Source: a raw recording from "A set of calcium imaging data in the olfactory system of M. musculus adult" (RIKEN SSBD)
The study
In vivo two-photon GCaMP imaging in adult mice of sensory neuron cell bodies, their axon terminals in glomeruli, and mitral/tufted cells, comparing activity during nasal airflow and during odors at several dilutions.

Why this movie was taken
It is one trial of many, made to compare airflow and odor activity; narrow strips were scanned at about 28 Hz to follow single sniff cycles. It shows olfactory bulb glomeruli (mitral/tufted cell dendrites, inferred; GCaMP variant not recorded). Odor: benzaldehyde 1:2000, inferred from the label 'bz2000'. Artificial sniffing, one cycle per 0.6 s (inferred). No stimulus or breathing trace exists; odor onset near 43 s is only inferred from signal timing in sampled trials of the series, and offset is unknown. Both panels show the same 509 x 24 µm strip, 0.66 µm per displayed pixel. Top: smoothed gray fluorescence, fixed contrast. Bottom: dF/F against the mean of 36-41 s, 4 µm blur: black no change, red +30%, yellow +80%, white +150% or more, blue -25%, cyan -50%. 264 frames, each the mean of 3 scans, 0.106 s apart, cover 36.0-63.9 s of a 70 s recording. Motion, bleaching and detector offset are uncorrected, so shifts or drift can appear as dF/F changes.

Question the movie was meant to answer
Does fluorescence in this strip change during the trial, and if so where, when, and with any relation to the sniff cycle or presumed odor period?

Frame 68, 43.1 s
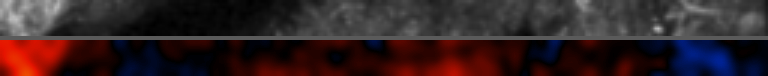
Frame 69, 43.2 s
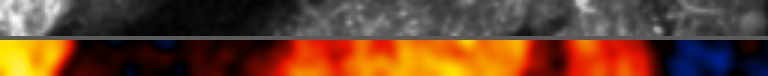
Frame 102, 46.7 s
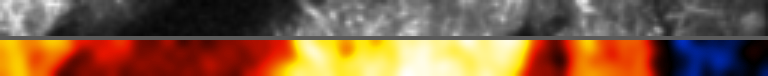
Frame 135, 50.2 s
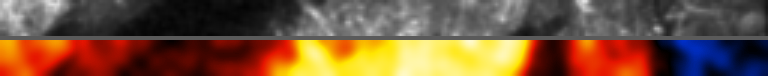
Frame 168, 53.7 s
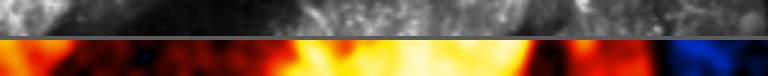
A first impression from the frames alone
Airflow beat is abolished during the odor-like response and returns larger. Frames: an 11% beat at 0.6 s shrinks to about 1% while other territories are excited, with calcium 6-14% below reference. It returns from 55.9 s, soon reaching crests of about 20% or more, and lasts to the end. Knowledge: sensory neurons can be driven by airflow, and glomeruli can be laterally inhibited. Inference: odor removes airflow drive by inhibition or at the receptor, followed by rebound or a gain change. The enlargement is the least expected part. It is one trial, without a breathing trace.

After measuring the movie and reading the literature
Odor silences an airflow-paced patch, which returns stronger
In one mouse trial, a patch of smell-circuit dendrites that pulsed with every presumed artificial sniff went almost silent while a presumed odor excited its neighbours, then pulsed about 1.6 times more strongly than before.

The tests that would settle the cause cannot be run: there is no blank trial, repeat, airflow record or sensory-axon recording, and no other movie. What follows concerns one patch in one trial.

The patch contains fine dendrites beside a rounded profile. Before the presumed odor it brightens and dims every 0.6 s, the presumed artificial sniff. At about 43.1 s the middle of the strip begins a large response, and the patch's next beat, due near 43.3 s, does not come. In all 17 cycles during the odor the beat is smaller than in any of the 12 before, and brightness sits 14% below reference. The dimming is deepest where the beat had been largest (rank correlation 0.89), as if the pulsing component had been removed. A small residue remains and rises late in the odor.

The beat returns at 55.9 s. In 7 of the last 9 cycles it exceeds the largest earlier cycle; after dividing by the raised mean, only 5 of 9 do, though 8 of 9 exceed the earlier median. Because I first outlined the patch by eye, I also chose blocks from the early beat alone. Of 27 in the patch, 26 lost more than half their beat and all 27 regained a larger one. The same rule found growth in 1 of 34 blocks at the left and none of 9 in the neighbour excited by the odor, but in 6 of 8 weak blocks in the middle.

Lateral motion cannot explain this: shifting the image changes brightness by at most 0.4%. Focus drift cannot be tested in a single plane and may contribute to the growth. Against a unique patch, the rounded profile and the gap also show a weaker post-odor increase. Against a simple gain change, the brightness rise does not follow the original beat map.

Loss of the beat fits odor suppression of mitral/tufted glomeruli, already published (nearest paper opened: PMC8578712). Inhibition in the bulb and inhibition at the receptor remain open; sensory neurons can show inhibitory responses too. The larger return fits rebound or release from inhibition, an inference; indicator nonlinearity may exaggerate it. The adjacent territory excited by odor ends dim and nearly without a beat, but during odor its decay brought the patch no relief, so a direct link is doubtful.

The likely source paper could not be read, and its figure may include this trial. The loss stands firmly, the growth moderately, the mechanism not at all.

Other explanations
1. Lateral motion. Imposed shifts on real frames are recovered with a shortfall of about 0.2-0.3 px. Shifting the reference image by up to 2 px vertically or 1 px sideways changes ROI brightness by at most 0.4%; the measured shift carries no 1.67 Hz beat above its control frequency. Excluded as the cause (<2%).

2. Axial (focus) drift. Not directly testable in one plane. Measured lateral drift after odor is 0.64 px vertically, possibly nearer 0.9 given the shortfall. Image correlation with early frames falls from 0.998 within the pre-odor period to 0.96; activity changes may cause this too. Loss: 3%. Contribution to the growth or raised mean: about 25%.

3. Light or electronic coupling from bright neighbours. Against: the middle beat is roughly in phase with the patch, so leakage would add; the dip follows the patch's own beat map; subtracting any of three nearby strips keeps the pattern, e.g. 4.0, 0.6, 6.0 units with the rounded profile. Under 3%.

4. Larger airflow after odor. Against: beats fall in left (8.5 to 5.9%) and R1 (4.4 to 0.9%). For, weakly: middle beats rise slightly (2.0-2.2 to 2.7-3.1%), although odor activity lingers there. About 7%.

5. Receptor-level inhibition with later sensitisation. Not excluded, about 40% for the suppression.

6. Reciprocal release from neighbour R1. For: R1 ends at -17% with its beat gone while the patch grows. Against: during odor R1 decays from about +200% to about +30% with no matching relief of the patch. About 25% as contributor.

7. Indicator nonlinearity at higher calcium. Could exaggerate the growth (about 25%); cannot explain the loss.

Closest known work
Nearest: PMC8578712 (passages opened). Same: odor-evoked suppressive GCaMP6f responses in mitral/tufted apical tufts, read as inhibition of ongoing spiking, persisting under GABA-B block. Different: the passages do not describe a sniff-rate beat that is lost and returns larger.

PMC11908152 (passages opened): mitral/tufted glomeruli suppressed in relation to excitation elsewhere; no post-odor beat in the passages. It cites Economo et al. 2016 (PMC6474342), which could not be opened.
PMC6597857 (passages opened): artificial inhalation; 9.5% of superficial tufted cells respond to clean air; suppression rare and dependent on baseline.
PMC7378796 and PMC13116878, passages opened: sniff-locked or airflow-driven baseline activity; the second names odor-inhibited glomeruli.
PMC7335155 (passages opened): sensory-neuron antagonism and inhibitory responses; supports rival 5.
PMC6397952 and PMC6662826, passages opened: responses to odor decrements and after odor.

Left as new, if it repeats: only the enlarged sniff-rate beat after suppression. The suppression is of a known kind. Only passages were read, so earlier reports of the return may exist.

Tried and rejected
- Frame duplication: none. Clipping: 0.05% of gray-panel pixels.
- Post-odor beat phase shift: seen, not claimed; a clock or frequency error of 0.003 Hz over 20 s would produce it.
- My draft said that static neighbours do not follow the pattern. Wrong for the rounded profile and gap, which follow weakly after odor; the strip at x 728-738 also beats (4.4, 0.6, 4.7%) without clear growth.
- My draft said that an imposed shift was recovered within 0.5 px; that single test was off by about 0.7 px vertically. A fuller calibration replaced it.
- The three-cycle windows of a check overlap one another in time; whole-cycle counts are used instead. Cycle p values are not used as evidence of repeatability.
- Registration first failed on a library argument, then was redone.
- Could averaging, cropping or projection produce this? Each frame averages 3 scans (0.106 s) against a 0.6 s cycle, constant throughout, so it cannot make the beat come and go. The 4 µm blur and dF/F colours were avoided by using the gray panel, itself lightly smoothed and 8-bit with an unknown detector offset. The excerpt stops at 63.9 of 70 s, so recovery cannot be judged. One plane and a 24 µm strip leave focus drift and glomerular identity open.

